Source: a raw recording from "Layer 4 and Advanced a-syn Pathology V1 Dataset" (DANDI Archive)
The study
Alpha-synuclein preformed fibrils, which seed Lewy-like aggregates, were injected into mouse primary visual cortex (V1), and neuronal calcium was later imaged there in vivo: in layer 4 at 3-6 months after injection, and in another mouse line at an advanced stage of pathology.

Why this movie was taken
It is one of many recordings collected to follow V1 activity, not chosen for what it shows. Live Scnn1a-Cre:GCaMP8s mouse 1151, 6 months after injection; the file does not say whether it received fibrils or was a control. The run is labelled DG, read as drifting gratings; stimulus times are not stored. Two-photon imaging of GCaMP8s, targeted mainly to layer 4 excitatory neurons, brighter when they fire; aggregates are not labelled. Left: fluorescence, fixed contrast. Right: same field, dF/F against each pixel's 30th percentile in this clip, 0% (black) to +116% (white); fine speckle is noise and embossed edges are tissue motion. A 59.6 s excerpt, 150 frames, 0.4 s apart, each averaging four raw 10 Hz frames, so fast events are blurred. Frames were rigidly aligned and smoothed; bleaching was not corrected. Spatial scale unknown; the view may be rotated or mirrored.

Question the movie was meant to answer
During a visual stimulation run, which labelled V1 cells change in fluorescence, when, and are the changes shared or separate?

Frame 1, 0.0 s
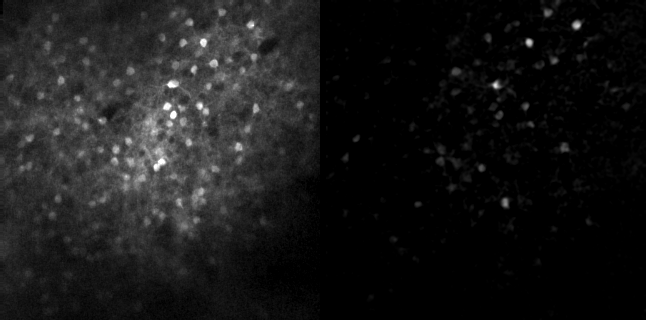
Layer 4 excitatory neurons in this mouse's primary visual cortex form the main cortical entry stage for visual input. From other work, thalamic axons drive them, neighbouring layer 4 cells amplify that drive, and local inhibition keeps firing brief and selective. Spikes admit calcium, which GCaMP8s reports as brighter fluorescence. Drifting gratings should therefore recruit different cells according to their tuning, while arousal or locomotion can raise many together. Fibril-seeded alpha-synuclein could disturb this balance, but this animal's treatment is unknown and aggregates are unlabelled, so pathology cannot be read here.

Many labelled somata sit in a glowing mesh of dendrites and axons; the larger dark gaps are probably blood vessels, the small round ones unlabelled cells. Only a minority of neurons are clearly above their own baseline, a few strongly and others weakly, scattered among quiet neighbours. The strongest in the close-up is a soma with a faint process. Some cells bright in raw fluorescence barely register in dF/F, so their brightness probably reflects expression or resting calcium. Activity is thus sparse and uneven, without a field-wide surge. Whether these elevated cells are responding to a grating or firing spontaneously, or are still decaying from earlier spikes, one frame cannot tell.

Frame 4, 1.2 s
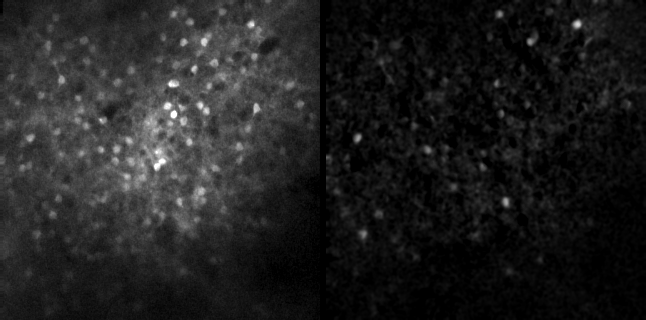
Individual layer 4 neurons are changing on separate schedules, so this looks like turnover of a small active set rather than one synchronized volley. The soma with the faint process, strongest in the close-up at the start, fades to less than half over the 1.2 s, as expected if it fired earlier and its calcium is now being pumped out and buffered. Meanwhile a neuron far to its side climbs steadily, a central one emerges and strengthens, and another lower down appears only at the end. One cell peaks briefly at about 0.8 s and then drops, while two others stay elevated, probably through repeated spiking.

Different tuning or receptive-field positions could stagger cells this way, but so could spontaneous firing; without stimulus times neither can be chosen. A faint, grainy rise spreads between the somata by 0.4 s and persists. Because quiet somata, neuropil and dark gaps, including vessels, all gain about 6-9% together, most of it is probably a change in whole-image brightness rather than shared input to dendrites and axons.

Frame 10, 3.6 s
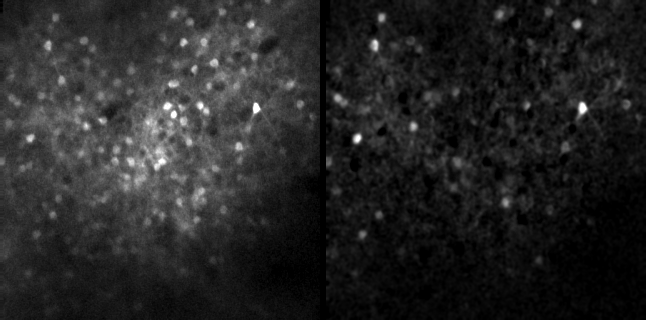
Layer 4 activity is broadening while keeping staggered, cell-by-cell timing. The clearest recruit is a neuron on the side opposite the steadily climbing cell. It is dark at 1.2 s; by 1.6 s its soma and thin dendrites stand out together, then the soma climbs to about 3.2 s and stays high while the dendrites become less prominent. Thin processes have high surface-to-volume ratios, so their calcium can rise and clear quickly; continued somatic brightness probably means repeated spiking.

Other cells follow different courses. One near the field edge appears at 2.4 s and is fading by 3.6 s; another above it steps up only at 3.6 s. The steady climber strengthens further, while one cell active at 1.2 s soon fades.

From about 2.0 s, a neuropil patch around the climber's side joins several weakly active somata, standing several percent above the opposite side, with dark, round, unresponsive spots among them. This could be shared local input, from a grating or an arousal change. The slower brightening of the whole field also lifts quiet somata and dark gaps by similar amounts, so it need not be neuronal.

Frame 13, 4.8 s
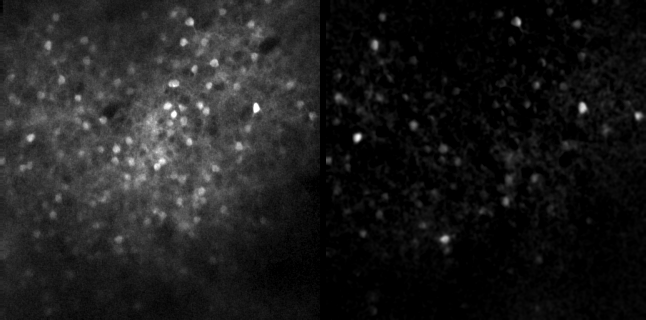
Layer 4 somata keep their separate schedules through a sudden dimming of the whole field. The diffuse signal between cells peaks near 4.0 s, weakens at 4.4 s and has largely collapsed by 4.8 s, apart from a faint patch on one side. In that last step quiet somata, neuropil and dark gaps all lose about 9-10%, while the tissue's fine structure stays the same. Most of the collapse is therefore probably a fall in image brightness, not the end of a common drive or a focal shift.

The steady climber stays strong through it, so it is probably still firing. The neuron opposite loses its visible dendrites first, then its soma dims, consistent with calcium clearing sooner from thin processes. Several earlier active cells near the field margin also fade. Meanwhile, one lower neuron and one at the edge emerge at 4.4 s, and another near the top, faint then, is distinct at 4.8 s with a thin process. These somata brighten against the dimming, so turnover continues, whether by tuning or spontaneously.

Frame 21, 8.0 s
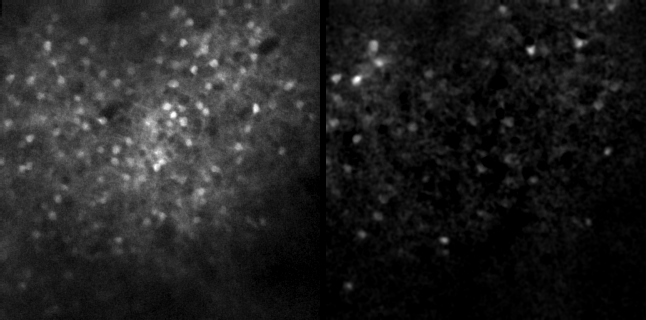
Layer 4 passes from one active set to another, with fewer active cells between them. The strongest soma at 4.8 s dims gradually through 8.0 s, and its counterpart across the field and the upper cell with the thin process also fade, consistent with calcium clearance as firing falls. The lower neuron outlasts them, probably through further spiking. The field looks almost silent at 5.6 s and again at 6.8 s, but image brightness drops about 10% at 5.6 s, rebounds by 6.0 s and sags again, while the streaked texture at 6.4 s is mostly tissue motion. These changes exaggerate the lull.

A local group then builds. A diffuse patch appears at 6.0 s, one soma sharpens within it by 6.4 s and brightens strongly by 7.6 s, when a second soma stands out along the patch. A nearby, previously fading cell rebrightens by 8.0 s. Clustered processes may share input here, though out-of-focus cells could add haze. By 7.6 s, several distant neurons, including two near the large vessel, also rise, by far more than the roughly 8% brightening of the whole image. A common drive is possible, but so is coincidence.

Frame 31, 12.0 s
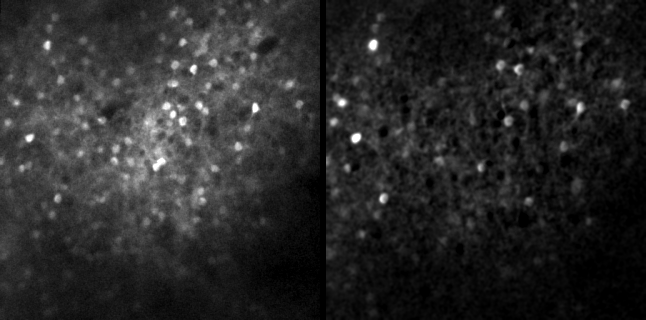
Layer 4 hands activity from the local group to a stronger, wider set of neurons. The group's brightest soma fades from 8.0 s and has lost more than half its signal by 10.4 s, but its upper neighbour dips and then flares by 10.8 s and stays bright, so shared haze did not bind these cells to one time course. Two neurons at the field margin are strong by 10.0 s. A third nearby, the same cell that climbed during the first seconds, has sunk to a low at 9.6 s and now climbs again to 12.0 s, probably through repeated firing, while the cell below it peaks near 9.6-10.4 s and declines. A distant soma with a thin process rises by 10.8 s.

Neuropil looks lowest at 9.2 s, but that step follows clear tissue motion at 8.8 s and also dims quiet somata and dark gaps by 7-11%. By 10.0 s a patch around the marginal cells stands over 10% above the opposite side, consistent with local shared input there. The wider rise to 12.0 s brightens quiet somata about as much as neuropil, so it cannot be taken as broad drive.

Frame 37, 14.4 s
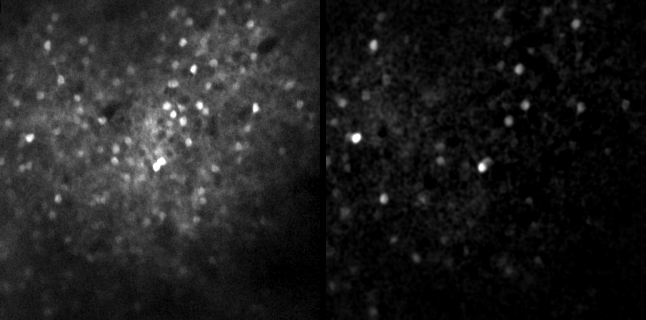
Layer 4 shifts from the marginal group toward a central set. An upper soma jumps by 12.4 s, holds to 13.2 s and fades, probably a burst or short train that tapers off. Lower down, one member of a touching pair climbs to 12.8 s and stays strong, probably through continued spiking. Its partner joins clearly only from 13.6 s; because it was dark while the first was brightest, signal spillover is an unlikely cause, so even adjacent cells fire separately. A nearby neuron dips by 13.2 s and returns at 13.6 s, when another appears near the large vessel. Most marginal cells fade, but one stays bright.

The diffuse signal remains raised until 14.0 s, then falls abruptly at 14.4 s, most completely on the vessel side, while several somata persist. Quiet somata, neuropil and dark gaps all lose about 8-10% in that step without tissue displacement, so it is probably mainly a fall in image brightness rather than a loss of common drive. What remains near the marginal cells may be local neuropil activity.

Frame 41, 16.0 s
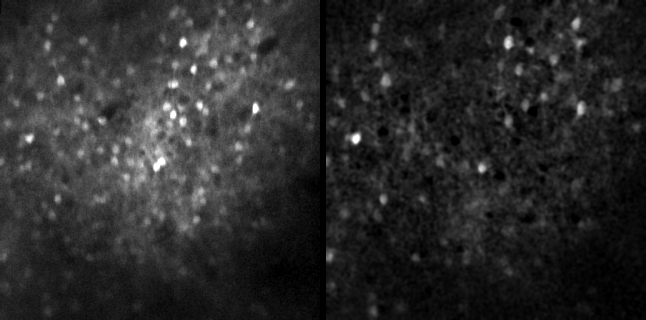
Layer 4 recruits a new set of neurons, many toward the large vessel. Two neurons step up at 15.2 s and peak near 15.6 s. One fills its branching dendrites along with its soma, as expected if strong input and back-propagating spikes both admit calcium. Meanwhile, the brighter member of the touching pair dims gradually through 16.0 s, as expected when firing tapers, while its partner is already weak and two central cells keep smaller signals. One marginal neuron stays bright, probably through continued spiking.

More somata join weakly by 16.0 s, several of them on the vessel side, so recruitment is still spreading. The diffuse signal partly returns by 14.8 s and rises again at 16.0 s, but in that second step quiet somata and dark gaps brighten with the neuropil, by about 5-7%. It is therefore poor evidence for shared input. Round dark spots, several matching labelled somata, stay out of this rise; some cells may be relatively silent, though slight stretching of somata shows that motion also shapes that frame's texture.

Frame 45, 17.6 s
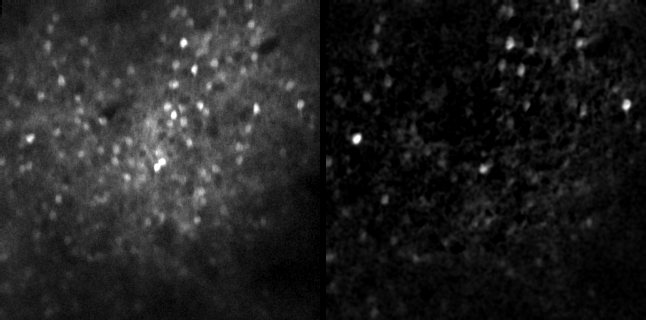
Layer 4 adds a new active neuron while earlier recruits wind down. Beyond the vessel-side group, a soma near the field margin emerges at 16.4 s, is strong by 16.8 s and holds to 17.6 s with a short process visible, a fast onset and plateau that suggest sustained spiking. Two upper neurons strengthen around 17.2 s, and another at the edge stands out by 17.6 s. Meanwhile the vessel-side neuron that peaked earlier falls away, and an upper cell on the opposite side dims, consistent with calcium clearance, while the persistent marginal neuron stays bright.

The diffuse signal weakens slightly to 17.2 s, then drops sharply at 17.6 s across the upper and central field, sparing part of the vessel side. Quiet somata and dark gaps dim by 7-8% with the neuropil and somata shift slightly, so a fall in image brightness plus motion accounts for most of it; the regional difference is the only part that could be neuronal. Most of the dark somata at 16.0 s blend into the neuropil by 16.8 s, so lasting silence of those cells is not established.

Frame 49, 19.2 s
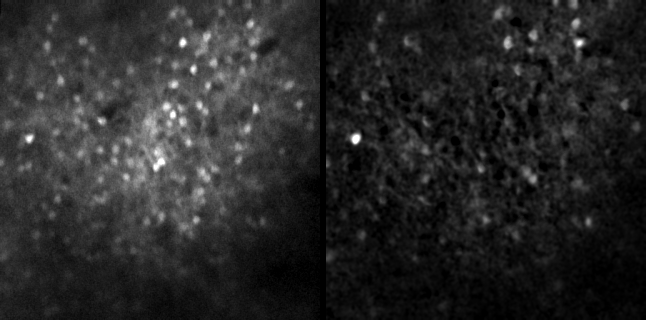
Layer 4 keeps turning over its active neurons. The field-margin soma with the short process dims stepwise from 17.6 s and has lost about half its signal by 19.2 s, ending its plateau; the central neuron in the touching pair also declines, as expected when firing drops and calcium is cleared. The persistent marginal neuron on the opposite side stays bright, probably still spiking. One upper soma strengthens at 18.4 s and remains active while its lower neighbour fades. A third cell close by jumps up only at 18.8 s and starts falling at once, as after a burst; another toward the upper margin is strong at 19.2 s, and an adjacent lower pair emerges over those last two frames. Nearby cells therefore still follow separate schedules.

The diffuse signal partly recovers by 18.0 s, dips at 18.4 s, then spreads by 19.2 s. Quiet somata and dark gaps rise 7-8% with the neuropil over that last interval, so image brightness explains most of the spread and a returning drive cannot be claimed. The many sharp dark spots at 19.2 s coincide with slight somatic displacement, so they are poor evidence for inhibition.

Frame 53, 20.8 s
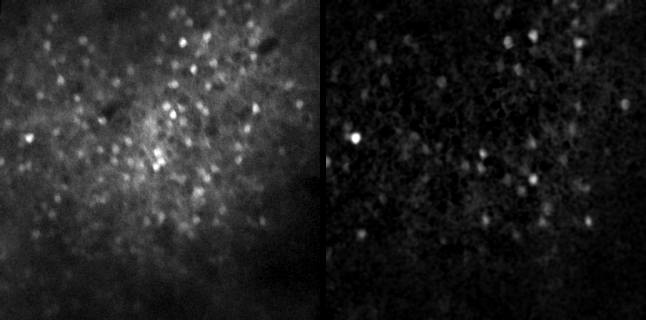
A small central group of layer 4 neurons becomes active as others wind down, while the diffuse signal thins. Two neighbouring central somata stand out at 20.4 s; a third just above them brightens only at 20.8 s, as does one cell of the fading lower pair. These rises against a dimming background probably reflect cell-specific spiking. The field-margin soma partly rebrightens at 20.0 s and then fades again, the persistent neuron opposite remains bright, and the upper-margin cell dims, consistent with calcium clearance. The upper soma that jumped at 18.8 s, and had nearly faded by 20.4 s, flares again at 20.8 s, probably a second burst, though dark displacement shadows beside it make the size of that step uncertain.

Neuropil is raised at 19.2 s, lingers at 20.0 s as a patch near the persistent marginal neuron, and is thin by 20.8 s. The overall fall of about 5-6% is shared by quiet somata and dark gaps, so it is probably mostly image brightness. The patch, several percent above the opposite side, could be brief local input. Streaking at 20.4 s shows that motion contributes.

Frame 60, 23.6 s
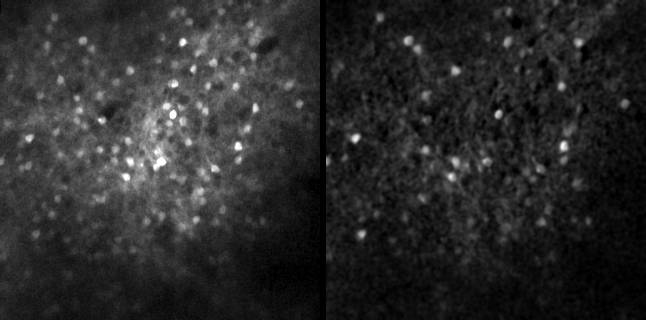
Layer 4 recruits a small set of neurons, then a broader set almost together. The earlier central group fades. The soma beside the smaller vessel flickers up at 21.2 s, drops, returns more strongly at 22.4 s and is weaker again by 23.6 s. By 22.4 s a central neuron, an upper pair and a cell below them are active; most hold or strengthen, probably through continued spiking.

At 23.2 s two vessel-side neurons jump together, and a lower central cell lights up with radiating dendrites, consistent with strong synaptic drive plus back-propagating spikes. Several neighbours join only at 23.6 s. This near-synchrony could reflect a common drive, visual or arousal-related, or chance overlap; the new somata are clear in raw fluorescence. The accompanying diffuse rise is weaker evidence, because quiet somata and dark gaps brighten with the neuropil, by about 5-6% in the last step.

The persistent marginal neuron begins to dim. The upper soma that flared at 20.8 s halves within 0.4 s and keeps falling, as expected for a short burst, though motion may have added to its peak.

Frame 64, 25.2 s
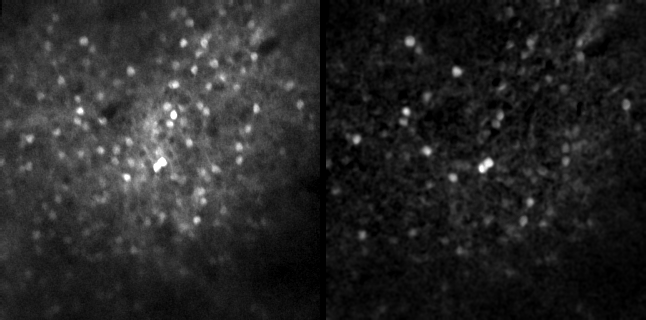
Layer 4 passes activity from the broad set of 23.6 s to a smaller, partly clustered set of neurons. The cell with radiating dendrites falls fastest, halving in one frame, and the vessel-side cells follow; a neighbouring central soma that joined at 23.6 s and the marginal soma opposite dim more slowly, so their firing probably tapers rather than stops.

The central touching pair, the one active near 13 s, comes on again in sequence, but in the reverse order. The member that joined second then now leads, jumping at 24.0 s; the former leader emerges at 24.4 s, and both are very bright by 25.2 s. Neither cell therefore consistently drives or precedes the other, and the two may be recruited by different inputs. Another close pair by the smaller vessel appears together at 24.0 s, then diverges as the upper cell strengthens and the lower fades.

Neuropil contracts to a patch beside the smaller vessel at 24.0 s, then declines only slowly and is still clearly raised at 25.2 s. Stretched somata at 24.4 s and edge shadows along the large vessel show motion, so small neuropil differences should not be read.

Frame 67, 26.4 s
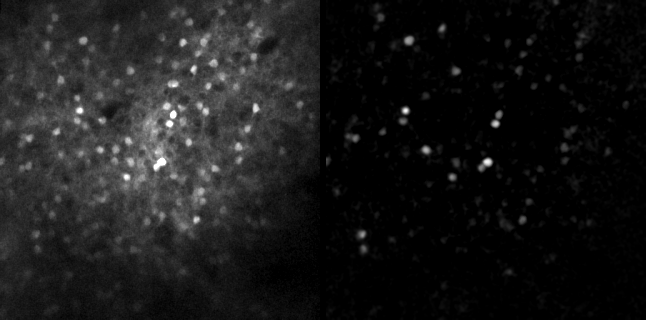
Layer 4 narrows to a few persistent neurons. The touching pair, both very bright at 25.2 s, now separates: the member that came on second dims clearly by 26.0 s and further by 26.4 s, while the leader stays bright, probably through continued spiking. Even if they share input, their firing does not end together.

Just above them, the lower cell of another close pair brightens at 26.0 s and holds, with little change in its neighbour. Two adjacent cells near the far lower margin also strengthen from 26.0 to 26.4 s, and one near the opposite margin fades out. The upper cell beside the smaller vessel remains active.

The grainy diffuse signal lasts until 26.0 s and disappears nearly everywhere at 26.4 s. Quiet somata, neuropil and dark gaps, including vessels, all lose about 9-11% in that single step, evenly across the field and without a change in tissue structure. This is best explained by a drop in image brightness, not reduced input or a focal shift. The active somata survive it.

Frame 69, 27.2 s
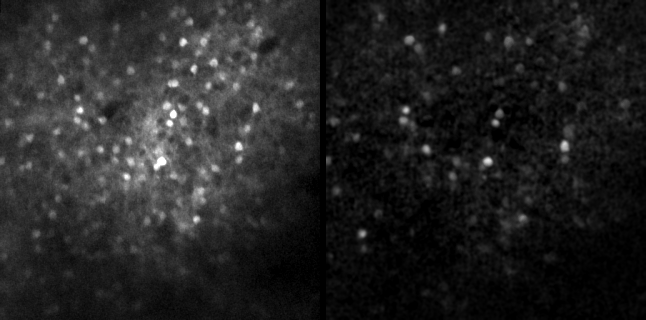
A few new layer 4 neurons switch on while others wind down. The clearest recruit is a soma toward the large-vessel side. It is weak at 26.8 s but strong by 27.2 s, and also bright in raw fluorescence, so it probably fired a burst. A fainter neighbour and a diffuse patch beside it rise together, suggesting local shared input or out-of-focus signal. An upper soma also emerges.

Elsewhere, earlier activity winds down. The dimmer member of the touching pair almost disappears while its partner stays bright, extending their separation. The lower cell of the close pair above has dimmed by 26.8 s, consistent with calcium clearance. Beside the smaller vessel, the upper cell weakens as the lower becomes comparably bright.

The grainy signal between cells stays low through 26.8 s and returns at 27.2 s. Quiet somata and dark gaps brighten with it, all by 10-11%, reversing the loss at 26.4 s, so both steps are probably changes in image brightness. The active somata, present throughout, show that the network was not quiet in between. Dark patches among the central cells at 27.2 s may reflect slight displacement rather than suppression.

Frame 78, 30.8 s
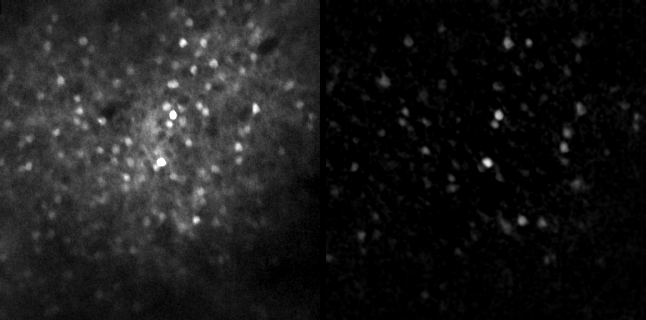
Layer 4 passes from two brief, nearly coincident bursts to a more dispersed set, while one central neuron keeps going. The large-vessel-side soma and a distant cell below the smaller vessel both peak around 27.6-28.0 s, then fall to half in about two seconds, slower than this indicator alone usually decays, so firing probably tapers as calcium is cleared. Their shared timing could reflect a common input, but one coincidence cannot show it. The bright member of the touching pair stays strong throughout, probably still spiking, as its partner fades away.

The upper cell of the close pair above dips at 28.8 s, recovers by 29.6 s and holds to 30.8 s. Near the top, one soma holds from 28.4 to 30.4 s and then drops, while its neighbour returns by 30.4 s. The diffuse patch beside the vessel-side soma has become a distinct cell by 30.4 s, brightening as that soma fades, so it is probably a separate neuron rather than spillover.

The diffuse signal dips at 28.8 s, partly recovers, then nearly vanishes at 30.8 s. Quiet somata and dark gaps lose about 4-5% and 11% in those falls, like the neuropil, so image brightness explains most of both.

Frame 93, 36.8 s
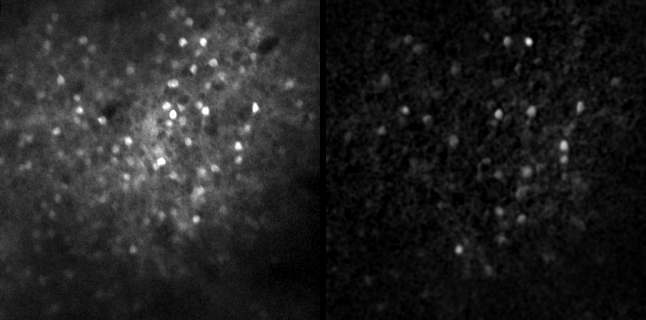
Layer 4 retires its most persistent central neuron and hands activity to cells on one side of the field. The bright member of the touching pair dims from 30.8 s with a brief rebound near 35 s and is weak by 36.8 s, as expected when sustained spiking winds down and calcium is cleared. The upper cell of the close pair above it peaks at 33.6 s, then falls to a lower plateau. An isolated lower neuron is strong by 33.6 s, and another central cell peaks near then and declines.

Near the top, two neighbours separate: one returns by 34.0 s while the other is almost silent, but the second climbs from 35.2 s and by 36.0 s is intensely bright with a thin process, probably after a burst. A vertical pair near the margin is weak at 33.6 s; its upper cell flares by 35.2 s, about a second ahead of its partner.

The diffuse signal is raised at 33.6 s, low from 34.4 to 36.0 s and grainy again by 36.8 s, with motion clouding the 32.0 s rise. Quiet somata and dark gaps follow it by similar amounts, about 6-8%, so image brightness probably sets it and its timing says little about input during the flares.

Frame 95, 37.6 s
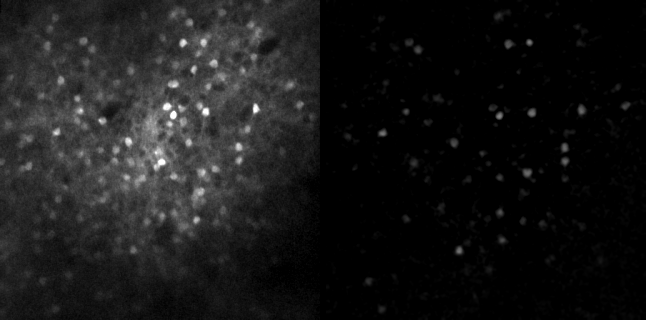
Layer 4's recent flares wind down while many somata stay above baseline. The intensely bright neuron near the top dims at each step and loses its process, while its neighbour, after a first drop, holds, so the two become similar again. In the vertical pair, the upper cell halves while its lower partner falls less, until they nearly match. Decay over several tenths of a second fits calcium clearance after a burst, with the partner probably still spiking. Several central neurons decline only slightly.

The grainy signal between cells is lost in two steps, thinning at 37.2 s and almost gone by 37.6 s. Across them quiet somata, neuropil and dark gaps all lose about 11-12%, so the loss is probably mostly image brightness rather than a weaker common drive to dendrites and axons; somata stand out more because the haze around them has dimmed. The same dimming removes part of every active cell's signal, so small declines should not be read as falling activity.

A far-margin soma emerges by 37.6 s, and several scattered cells become faintly visible. Appearing together as the background dims, they are weak evidence for new firing.

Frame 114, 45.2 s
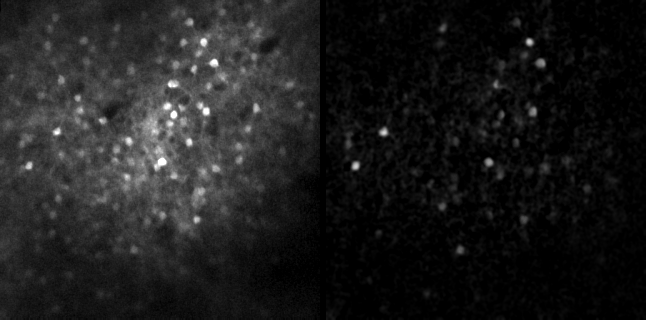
Layer 4 empties one weakly active set of neurons, then concentrates activity in a few strong cells. Most somata visible at 37.6 s fade by 38.8 s, including scattered ones that had appeared as the background dimmed, which supports doubting them as new firing. Two neighbours near the top then exchange roles: one stays up at 38.8 s while the other dims, but by 40.0 s the second is bright and the first weak.

The cell below that pair rises by 40.0 s, dips, becomes intense at 41.6 s, stays high to 43.2 s and is fading at 44.0 s, so it probably fired for well over a second before activity tapered. A far-margin neuron also appears by 40.0 s but stays strong through 44.0 s, probably through repeated spiking. A central soma, the longer-lasting member of the touching pair, builds more slowly from 41.6 to 44.0 s, so the same cell is recruited again. One near the smaller vessel flares only by 45.2 s.

The diffuse signal rises at 40.0 s, falls by 41.6 s and returns patchily. Quiet somata and dark gaps follow the first two changes by similar amounts, about 8-9%, so these are mainly image brightness; ring-like edges at 40.0 s add motion.

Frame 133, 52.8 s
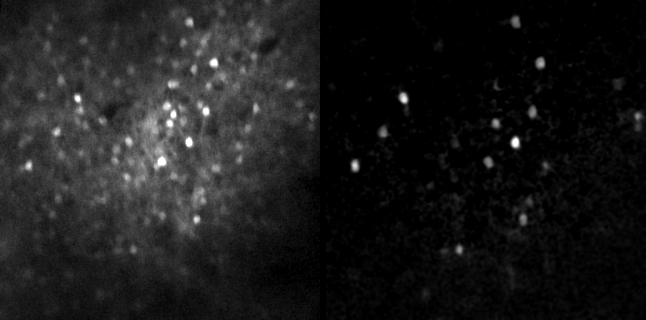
Layer 4 passes through a sparse stretch, then recruits many separated neurons almost together. At first an upper soma stays strong through 47.6 s while the neuron that flared near the smaller vessel fades. The field looks nearly empty at 48.8 and 50.4 s, but quiet somata and dark gaps dim with the neuropil, by about 10%, in both dips and recover between them, so image brightness deepens the lull. Nor is it silent: a soma touching the upper one flares at 48.4-49.2 s, and the far-margin neuron remains active, dipping near 50.0 s.

At 50.8 s the top soma is already intense and several cells at both margins, above the centre and beside the smaller vessel have begun to rise. The soma beside the vessel and a central one, weak until then, are intense by 51.6 s, about half a second behind the top soma, and the far-margin neuron rises again with them. All are clear in raw fluorescence and exceed the roughly 10% brightness recovery, so they probably fired bursts. So many onsets within a second suggest a shared drive, visual or arousal-related. By 52.8 s the top soma dims while the other two persist, probably through continued spiking. Stretched somata at 52.8 s make that frame's uneven neuropil unreliable.

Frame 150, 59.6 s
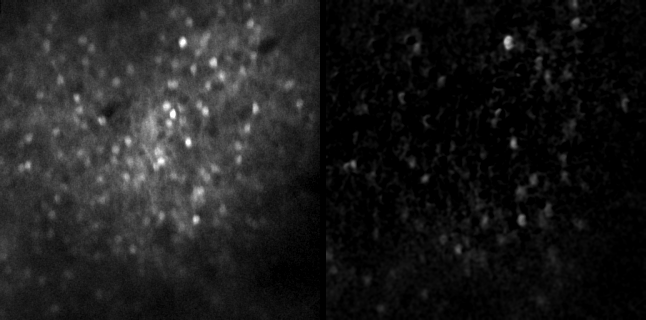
Layer 4 rekindles the set it was already using, lets it wind down, and passes activity to different neurons. At 54.0 s the signal between cells is almost absent while scattered somata stay active; quiet somata and dark gaps had dimmed by about 10% with it at 53.6 s, so this is probably mostly image brightness. At 54.8 s the upper soma, the central neuron, the cell beside the smaller vessel and the far-margin one all brighten in one frame, by more than the 7% that quiet cells gain. Renewed spiking with some shared drive is likely, and all four are still strong at 56.0 s; displacement makes the 55.2 s frame unreliable.

By 57.2 s the upper soma dims while the central neuron and the far-margin one hold, probably through continued spiking. Both fade over the next two seconds, as firing tapers. A soma bordering a small dark gap, probably a vessel, appears by 58.0-58.4 s and is largely gone by 59.6 s. A cell near the top, weak at 58.4 s, becomes the strongest by 59.2 s.

The faint diffuse return at 56.4-57.2 s and its loss at 57.6 s are shared by quiet somata, and the texture at 59.6 s is mostly motion edges. Without stimulus times none of these changes can be assigned to gratings.

